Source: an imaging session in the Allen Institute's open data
# Volleys, a 6 Hz rhythm and linked synapses on one visual cortex neuron

The neuron described here received a rhythm that was not on the screen. While a mouse watched stripes drift past at two cycles per second, the excitatory synapses on the cell sometimes fell into step and released glutamate in six packets per second, for about a second at a time. Six of the eight directions of motion could set this off. The two remaining directions, which share one stripe orientation, almost never did.

Timing mattered elsewhere too. The average input predicted which gratings the cell liked, but its individual bursts of output tended to follow brief volleys that the stimulus did not dictate. And a few synapses, up to 91 µm apart, released together as though one axon served them all. These are observations on one cell in one mouse over 24 minutes.

## The cell and the experiment

A pyramidal neuron in layer 2/3 of primary visual cortex collects thousands of excitatory synapses. Other work shows that those on its basal dendrites, the skirt of branches around the cell body, come largely from layer 4 and from neighbouring pyramidal cells. The inputs prefer many different stimuli, yet the cell responds to only some.

This neuron lay about 205 µm deep in the primary visual cortex of a three-month-old wild-type male mouse. Its depth and shape suggest a layer 2/3 pyramidal cell. It carried a fast green glutamate sensor, iGluSnFR4f, which reports transmitter arriving at single synapses (Aggarwal and colleagues, 2025), and a red calcium sensor, jRGECO1a, whose signal in the cell body stands in for firing. A SLAP2 two-photon microscope followed both, giving 200 samples per second.

Glutamate was measured at 154 sites in two planes, on four basal dendrites and 22 to 135 µm from the cell body. I call the sites synapses, although some may blend neighbouring inputs. They report what presynaptic axons release, and say nothing about how strongly each synapse excites the cell.

The mouse was head-fixed on a running disc and had no task. Full-field gratings drifted in eight directions for two seconds each, with one-second pauses and interleaved blank trials. Each condition had 48 usable repeats. No running, pupil or eye signals are available, so shaking of the image is the only clue to the animal's state.

## Single synapses are sparse and varied

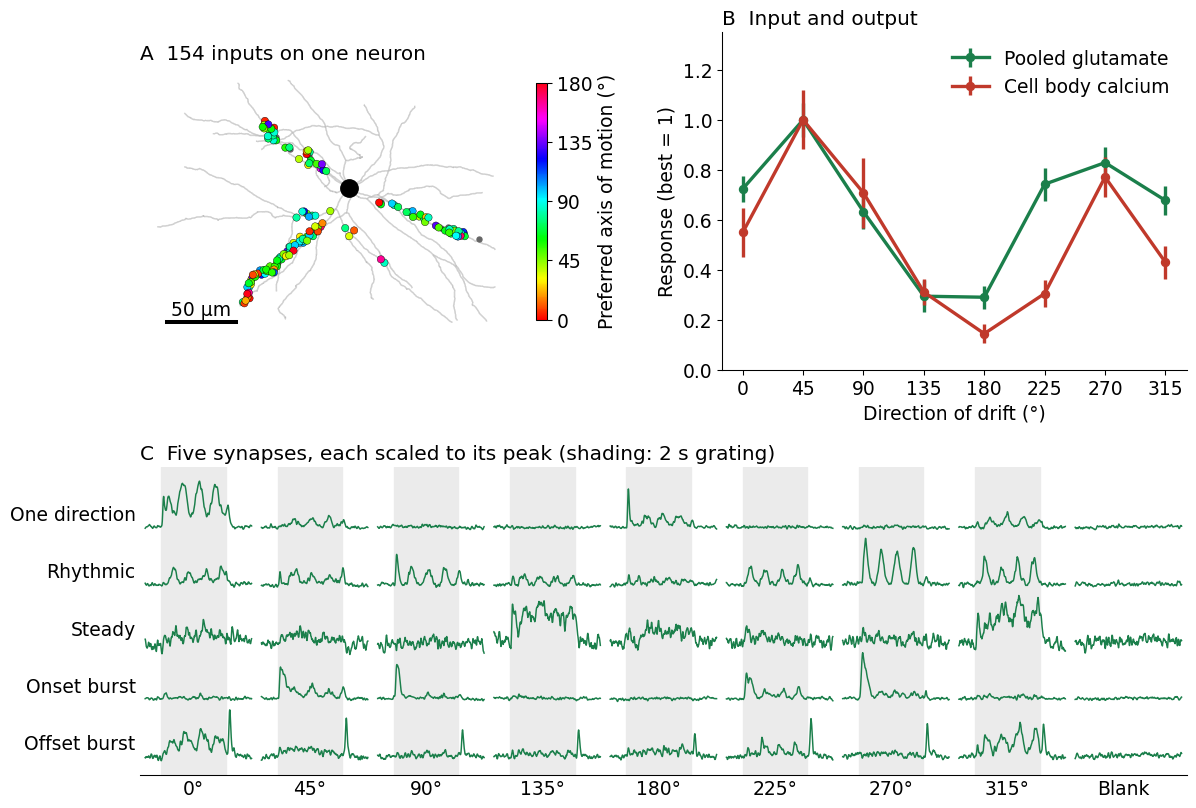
Release was brief and infrequent. An isolated glutamate event lasted about 30 ms at half height. The median synapse produced 0.38 detectable events per second, and the middle 80% of synapses produced 0.18 to 0.84. Gratings raised the mean rate only from 0.32 to 0.54 per second. Small events were surely missed, so these rates are lower bounds. Activity was fairly evenly shared, with the busiest tenth of the synapses supplying a quarter of the events.

Sparse as it was, the input was fast and informative. Pooled glutamate began to rise about 35 ms after a grating appeared and peaked near 105 ms. Of the 154 synapses, 144 distinguished among directions, and 135 still did once the signal common to all sites was discounted. The pattern across synapses identified the direction on 94% of held-out trials, and on 70% from the first 150 ms alone, where guessing gives 12.5%.

Some synapses had marked personalities (panel C). One released 4.1 events per second for its best direction and 0.1 or fewer for four others. Another pulsed once per passing stripe, while a third released steadily for either direction along one axis. One responded mainly at grating onset. Another gave a sharp burst when the grating vanished, even after directions it had largely ignored. About ten synapses increased their release at offset, and seven were suppressed by gratings overall. The likeliest source of this variety is the presynaptic population, which is known to include simple cells that follow each stripe and complex cells that do not.

## Every sampled dendrite leans the way the cell does

The cell body responded best to motion at 45°, next best at 270° and 90°, and least at 180°. The plain average of all synapses had much the same profile (panel B above), with a correlation of 0.81 across the eight directions (p = 0.005). The match held when input and output came from separate trials, at 0.77 and 0.82.

This bias was carried by many synapses. Of the tuned ones, 76% preferred an axis of motion within 45° of the cell's, against 50% expected by chance. The share was about two thirds when only distinct release events were counted, which leaves out a diffuse glutamate signal common to the sites. Without the 15 strongest responders, the match was still 0.82. Each of the four dendrites resembled the cell body on its own, with correlations of 0.59 to 0.78.

Like-tuned synapses did not gather in patches. Tuning curves correlated at 0.20 for neighbours 3 to 10 µm apart, and at 0.18 for synapses on different dendrites. Only sites closer than 3 µm were more alike, at 0.36, and at that range shared light or spreading glutamate could be responsible.

The cell probably inherits its preference from a surplus of like-tuned partners whose contacts are scattered over the tree. That would fit the finding that cutting off individual dendrites barely changes the orientation preference of such neurons (Park and colleagues, 2019). The surplus could reflect selective wiring or a bias of this whole patch of cortex, and one cell cannot tell the two apart.

## Six directions can start a 6 Hz rhythm, and two hardly ever do

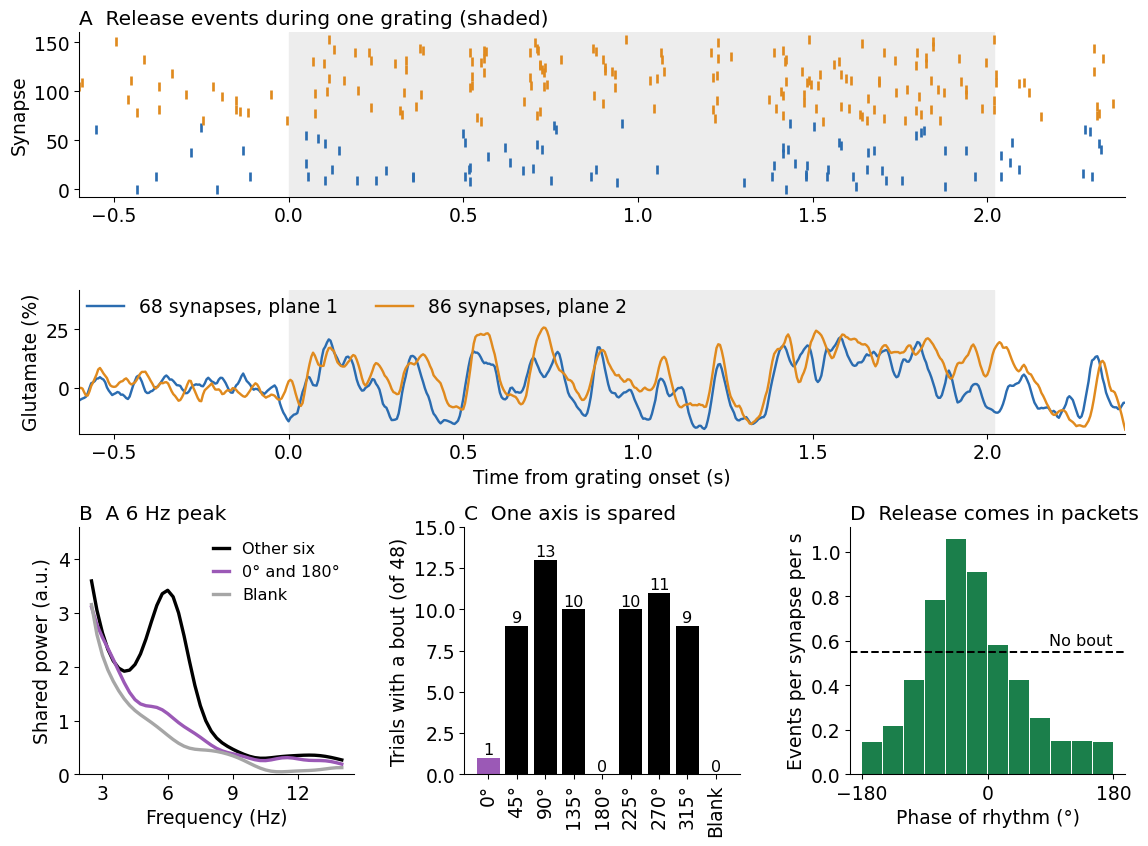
On 73 occasions, the synapses in both imaging planes began to release in unison at about 6 Hz. Most bouts had frequencies between 5.4 and 6.3 Hz. They lasted about a second and together filled 5.6% of the time. Panel A shows a strong example.

The rhythm rearranged release without adding to it. Within a cycle, the rate swung from 0.14 to 1.06 events per synapse per second, more than sevenfold. The mean rate during gratings was actually lower in bouts than outside them, 0.44 against 0.55. One hundred of the 154 synapses were locked to the rhythm of the other plane, and nearly all favoured the same part of the cycle. The cell body followed: its 23 calcium events during bouts clustered near the glutamate crests.

The surprise, which the experiment was not designed to test, was which gratings produced it. Bouts appeared on 62 of 288 presentations of six directions, or 22%, spread evenly among them. They appeared on just 1 of 96 presentations at 0° and 180°, and on none of 48 blanks. Shuffling the directions 10,000 times never left an axis so empty. The contrast did not depend on how a bout was defined, because power at 5 to 7 Hz shared by the two planes was 2.7 times greater for the six directions, although only 1.7 times in the last third of the session.

The amount of excitation reaching this cell does not explain the difference. Gratings at 135° and 180° evoked equally weak pooled glutamate, yet produced ten bouts and none. The 0° grating evoked more than twice as much glutamate as either and produced one.

Six hertz is three times the stripe frequency, so the rhythm could have been an overtone of the visual response. However, on average less than a tenth of its power kept a fixed phase to the stimulus, and nine bouts were centred after the grating had gone. Tissue movement is also an unlikely cause. On a scale from 0 to 1, the rhythm had a coherence of only 0.18 with the brightness changes that movement causes at the cell body. Bouts were in fact commoner when the image was steady, occurring on 25% of presentations of the six directions against 11% when it shook.

Visually evoked rhythms of 3 to 5 Hz are known from voltage recordings in awake mouse visual cortex (Einstein and colleagues, 2017), and similar rhythms have been tied to the loop between thalamus and cortex (Nestvogel and McCormick, 2022). The bouts here are probably a slightly faster relative, seen from the side of the synapses. Why one axis is spared is open. My guess is that it engages the wider loop differently, or evokes eye movements or arousal that block the rhythm. Bouts also became rarer late in the session, with 27, 27 and 8 affected presentations in successive thirds, which points to a dependence on state or habituation.

## Output follows a brief volley across the sampled dendrites

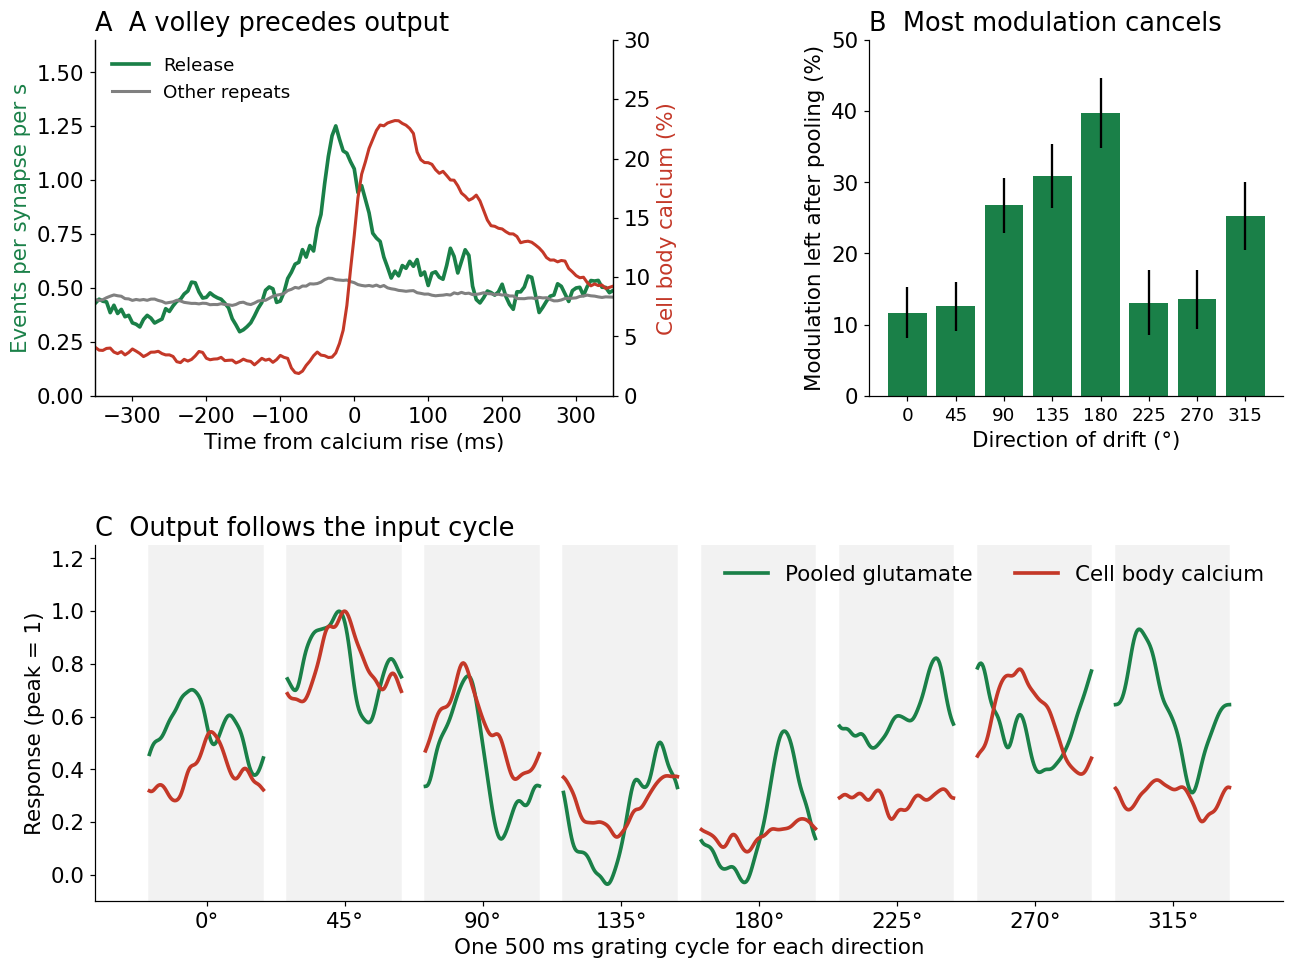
The cell body produced large calcium transients, probably bursts of spikes, only occasionally. Its best direction evoked a detectable one on 46% of trials, falling from 11 of the first 16 to 4 of the last 16 as the calcium signal weakened. What distinguished the moments when it did?

Averaged over more than 130 transients, release surged in a volley about 55 ms wide that peaked roughly 30 ms before the calcium was halfway up (panel A). In a 60 ms window leading into the rise, an average of 10.3 of the 154 synapses released. At the same moment in other repeats of the same stimulus, only 5.5 did. Most of the surge was therefore particular to that trial. It came before the calcium and was equally clear in the plane that did not contain the cell body, so leakage of the calcium signal cannot account for it. Its size varied: about four in five transients followed more release than usual, but only about a third followed a dozen or more synapses.

The volley had no favoured address. Release rose 1.8 to 2.1 times on each of the four dendrites. It rose 1.8 times at synapses tuned like the cell and 1.9 times at those tuned unlike it. No synapse was detected in more than 31% of the volleys. The set of partners was biased towards the cell's preference, but the volleys drew on a changing cast, whatever their tuning.

A volley was seldom enough for a large transient. Of 798 moments when about a dozen or more release events fell within 60 ms, only 8% were accompanied by a detected transient, although that is six times chance. The figure was 18% in the first five minutes, when the calcium signal was strongest, and single spikes were probably missed throughout. Total glutamate over a whole two-second presentation said little about trial-to-trial changes in output, with a correlation of 0.16.

The probable mechanism is a momentary rise in the synchrony of the surrounding network, which carries the cell over threshold when inhibition and the many unseen synapses allow it. A dendritic spike confined to one branch is not needed to explain these observations, although they cannot rule one out.

## Most of the stripe rhythm cancels, and the cell follows the remainder

Nearly all synapses, 146 of 154, followed the 2 Hz passage of the stripes for at least one direction. They peaked at different points in the cycle, presumably because their presynaptic cells view slightly different places or prefer opposite contrasts. When pooled, only about 12 to 40% of their modulation survived, depending on direction (panel B above).

The cell body tracked what was left (panel C above). Its calcium rose and fell with the pooled glutamate cycle about 50 to 75 ms later, a delay that includes the sensor's own, with a correlation of about 0.55 on separate trials.

What survived does not explain the largest mismatch between input and output. The cell responded 3.3 times more to 45° than to the opposite direction, 225° (95% interval 2.2 to 5.0). Its pooled input differed only 1.35-fold (1.1 to 1.7). A spike threshold would favour input that arrives in crests, but the synapses cancelled equally well in these two directions, leaving about 13% of their modulation in each. The largest share survived at 180°, the direction the cell liked least, and the 315° grating also produced good crests and little output. Taking crest height into account did not reliably improve the match between input and output tuning.

The remaining rhythm thus seems to shape when in the cycle the cell fires more than which direction it prefers. A threshold that magnifies a modest difference in mean input could supply that preference, as could inhibition, unequal synaptic strengths or the unsampled dendrites.

## A few distant synapses behave as if they share an axon

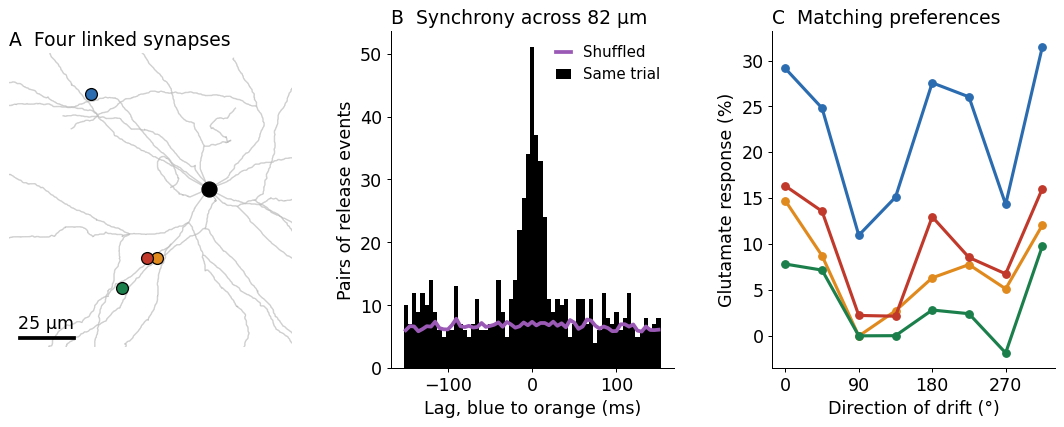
Most pairs of synapses were nearly independent at fine timescales. A typical pair released within 10 ms of each other only 1.3 times as often as the stimulus alone would predict. But 31 of 11,611 pairs more than 3 µm apart showed a sharp peak of synchrony, stronger than any seen when their records were shifted in time. About half of these owed much of it to the 6 Hz rhythm, and no longer stood out when the most rhythmic quarter of the recording was set aside.

The most striking group had four members. Three lay within 22 µm of each other on one dendrite. The fourth lay on another dendrite, 80 to 91 µm away in a straight line. It released together with each of the three four to five times as often as expected. The link persisted between gratings: for the pair in panel B, 16% of one synapse's events had a partner at the other, against 2% by chance. It also held outside the 6 Hz bouts and when the image was steady.

All four had nearly the same tuning, with correlations of 0.85 to 0.92. That tuning was unlike the cell's own, dipping at 90° and 270°, where the cell responded well. Optical leakage is an unlikely explanation for the distant link. Most events at one site had no partner, and when both sites released, the sizes of their events were only weakly related (correlations of 0.1 to 0.2).

The simplest reading is one presynaptic neuron making four contacts, each releasing unreliably when a spike arrives. Electron microscopy of a small block of mouse layer 2/3 shows that about 11% of connections between pyramidal cells have multiple synapses and that paired contacts lie a median of 46.5 µm apart, although only 5 of 1,735 connections had four or more (Dorkenwald and colleagues, 2022). If this group is such a connection, having several contacts does not require sharing the target's preference.

The tightest pair in the recording belonged to a different group. Its members were 6.6 µm apart, and 56% of the events at one were matched at the other, as if an axon ran along the dendrite and touched it twice. Here the event sizes did go together (correlation about 0.5), which could reflect shared bursts of spikes or spread from the stronger site. No axons were traced. Several synchronous pairs had dissimilar tuning and many chained into a larger web, so tightly synchronised presynaptic cells or blended sites probably account for some of them.

## What remains uncertain

The cell body's calcium response fell by more than half between the first and last thirds of the session, from 3.4% to 1.4%, while the pooled glutamate response held at 5.5% and 6.2%. Fading of the red sensor is the plainest explanation, although a real loss of excitability is possible. The match between input and output tuning survived in every third (0.77 to 0.81), and in both steady and shaky periods (about 0.7 or better).

The synapses are a small sample, found because they were active, and include no apical or inhibitory inputs. Within that sample, the cell's preference looks like a broad bias in whom it listens to, and the timing of its output looks like a product of when the network acts together. Whether the 6 Hz rhythm spares the same axis in other mice is the question this session most clearly raises.

